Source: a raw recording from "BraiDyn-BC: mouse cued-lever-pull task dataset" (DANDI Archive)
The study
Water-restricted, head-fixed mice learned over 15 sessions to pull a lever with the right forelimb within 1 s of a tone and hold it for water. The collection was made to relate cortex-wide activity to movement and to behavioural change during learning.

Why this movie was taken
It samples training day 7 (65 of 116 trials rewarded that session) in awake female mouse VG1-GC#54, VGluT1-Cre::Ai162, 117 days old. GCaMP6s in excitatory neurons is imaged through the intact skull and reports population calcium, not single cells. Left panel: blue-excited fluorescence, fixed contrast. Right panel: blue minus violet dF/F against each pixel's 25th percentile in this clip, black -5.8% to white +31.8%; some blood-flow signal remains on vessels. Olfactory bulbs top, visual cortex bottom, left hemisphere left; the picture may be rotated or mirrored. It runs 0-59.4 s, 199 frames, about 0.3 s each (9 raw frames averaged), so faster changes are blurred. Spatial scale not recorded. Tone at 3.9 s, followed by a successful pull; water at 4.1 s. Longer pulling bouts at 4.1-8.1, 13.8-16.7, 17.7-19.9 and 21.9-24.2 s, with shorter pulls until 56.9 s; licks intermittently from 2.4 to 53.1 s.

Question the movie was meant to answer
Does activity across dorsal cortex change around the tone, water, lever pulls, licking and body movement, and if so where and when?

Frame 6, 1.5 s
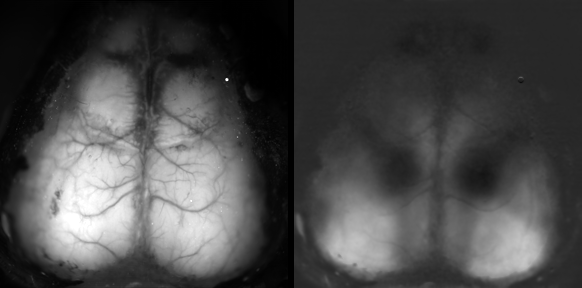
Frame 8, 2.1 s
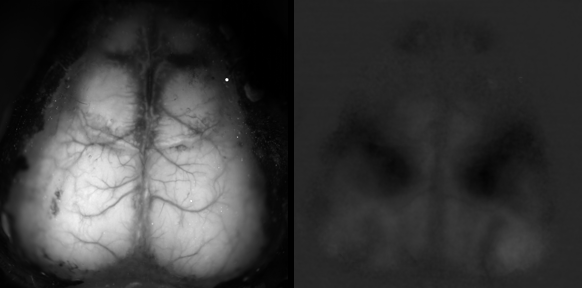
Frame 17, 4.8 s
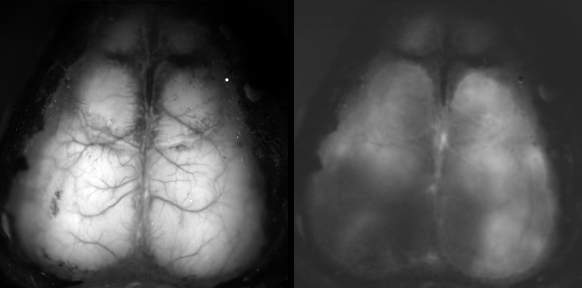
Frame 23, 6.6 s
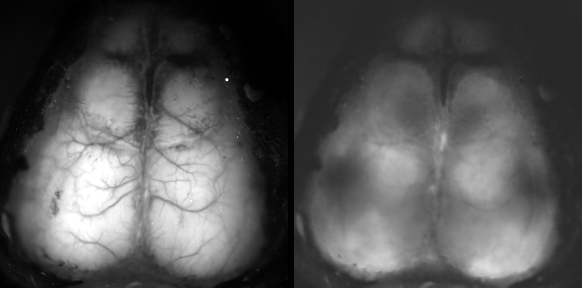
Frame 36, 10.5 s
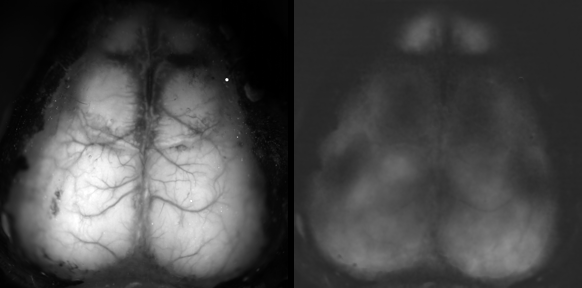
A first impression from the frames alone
Visual volleys with limb cortex quiet often come just before a lick or pull, then hand over to sensorimotor cortex. Seen: visual volleys with low or unrecruited limb cortex at 1.5, 11.1, 36.9-37.2 and 52.5 s are followed within about a second by a recorded lick (2.4 s) or pull (11.7, 37.4 and 53.1 s), and limb cortex rises around or after that event. The 34.5-35.4 s volley is an exception, with no pull until 37.4 s, and the 33.6 s pull had no comparable visual lead. Established: arousal and movement preparation can change visual and somatosensory cortex in different directions. Inference: the volley may mark an arousal, gaze or decision transition that raises the chance of self-initiated action, rather than a response to movement. Actions are frequent in this clip, so chance coincidence is a serious alternative.

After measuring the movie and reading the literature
Visual bursts recur; link to action unproven
Visual areas of the mouse's cortex sometimes light up on both sides while the nearby limb area stays quiet, but in this one-minute recording a lick or lever pull followed 4 of 9 such bursts, no more than chance gives in so active a mouse, and across six recordings the answer depends on how a burst is defined.

First, what could not be tested: no eye, whisker or paw video was available, so nothing here shows what causes the volleys.

The volleys themselves are seen. Three of the reader's four pre-action events, and the 34.5 s exception, are bilateral visual rises of about 9 to 19% while limb cortex changes by 2% or less. At 11.1 s limb cortex is not dark but still decaying from earlier activity. The fourth event, 52.5 s, is near-global: frontal cortex and midline rise too. Raw blue fluorescence shows the same steps, image shift is negligible and no frames repeat. A striking example recurs in the same mouse two training days later, and a strict detector finds volleys in 5 of 6 movies.

The link to action is not shown in this movie. The mouse starts 23 separate actions in a minute, so a random moment has about an even chance of one within 1.5 s. Volleys found without using behaviour were followed in 4 of 9 cases (chance 5.0) or, by the stricter rule, 2 of 4 (chance 2.2). Only 4 of 23 actions had one beforehand, and the limb rise afterwards matches that at times of equal limb level. The test can see a true link: limb rises meet actions in 65 of 88 cases against 29.7.

Over six movies the evidence conflicts. Strict volleys show nothing: 7 of 20 against 7.9, mean wait 2.58 against 2.68 s. But detectors based on visual minus limb signal give shorter mean waits (p 0.019 to below 0.001), mainly in this mouse on other days. Most of that survives when the visual trace is shifted in time, so it comes largely from limb cortex being low before an action; a residual at p 0.027-0.049 remains in one version. Against a real lead, excluding actions in the volley's own 0.3 s bin leaves 11 of 50 against 17.1. Averaging nine frames makes such near-ties impossible to order.

Mice were in darkness. Saccades can drive V1 without retinal input, state affects visual and somatosensory areas differently, and the source paper notes paws and nose moving before the lever. In the nearest study, on self-initiated pulls, visual cortex was the latest predictor and limb cortex the earliest.

Verdict: a real recurring pattern; chance timing in this movie; a small effect elsewhere neither shown nor excluded. The strict test had only 0.26 power for a 50% follow rate. Whole sessions with eye and face video could decide.

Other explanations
1. Arousal, gaze or decision transition that raises the chance of action (reader). For: shorter pooled mean waits with contrast detectors, mainly in this mouse on other days; rec_16130964 pre-action contrast p 0.004, but 0.092 for isolated uncued actions. Against: no excess in this movie, strict detector flat. About 0.15.

2. Low limb signal alone marks the gap before an action, the limb having decayed after the last one. For: V-shift null reproduces most of the shorter wait; limb dips before isolated actions in several averages. About 0.5 for the pooled effect.

3. Unrecorded small movements drive the volleys. For: source paper says forepaws and nose move before lever-pull onset and VISp follows pupil dilation; saccades drive V1 with retina silenced. Load is low at 1.5 s (0.1) and 11.1 s (0.3) but is a 2 s mean. Untested; compatible with the best explanation.

4. Near-global movement-onset activity read as a visual volley: holds for 52.5 s.

5. Averaging. Nine raw frames per 0.3 s bin blur order: a volley and action in one bin cannot be ordered, and excluding same-bin actions removes any excess (11/50 against 17.1). Slow GCaMP6s adds to this. Likely contributor to apparent 'lead' at 37.2 s (action 0.2 s later).

6. Hemodynamic, motion or display artefact for the pattern: under 0.05, raw blue agrees.

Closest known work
Nearest: PMC9671502 (opened, passages), Mitelut 2022, wide-field calcium before self-initiated lever pulls. Same: uncued pulls, dorsal cortex, activity before action. Differs: limb then motor cortex were most informative, visual cortex decoded latest, and variance changed before pulls in areas excluding visual cortex. This does not favour a visual predictor.

PMC5883328 (opened), Shimaoka 2018: running depolarises then hyperpolarises V1, only hyperpolarises barrel cortex. Same: area-dependent state effect. Differs: limb sensorimotor region was biphasic starting with depolarisation; voltage imaging; no volley-to-action timing.

PMC9534749 (opened by passages): saccades drive V1 with retina silenced. Same: a non-visual source for V1 bursts. Differs: single units, no limb cortex.

PMC12307678 (opened): source paper, VISp follows pupil dilation around pulls in one session.

Left as new: at most the specific visual-up/limb-quiet volley and a residual, unproven shorter wait to action. Literature search was 7 queries, titles and abstracts, so absence is weak.

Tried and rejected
- Strict detector, four thresholds: pooled p 0.74-0.90. It misses 37.2 and 52.5 s, two of the reader's favourable events.
- Contrast peaks, three thresholds and three windows, with and without tone actions: smallest 'after' p 0.058. 'Before' direction reaches p 0.017 and 0.032 without tone actions, unadjusted, so volleys may also follow actions.
- Volleys starting in quiet: strict 5/14 against 7.0; contrast 20/35 against 17.5 (p 0.24) and 17/27 against 14.0 (p 0.15).
- Per movie, contrast peaks: rec_16130964 4/6 (null 1.9, p 0.088) and rec_16131021 3/13 (null 6.3, p_low 0.062) point opposite ways.
- Action-triggered contrast: rec_16130964 p 0.004 (all), rec_16131099 p 0.048 with four isolated actions; others not.
- Handover: only rec_16130964 passes (8.57 against 5.17%, p 0.035), with one volley at the 3.8 s tone and two just before tones.
- Rise cross-correlation: peak at zero lag in 6 of 6 movies; slight visual lead here (0.28 against 0.18).
- ROIs set by eye and checked with seed maps; approximate in other mice, visual ROI near the edge in rec_16130778. All p values are uncorrected.

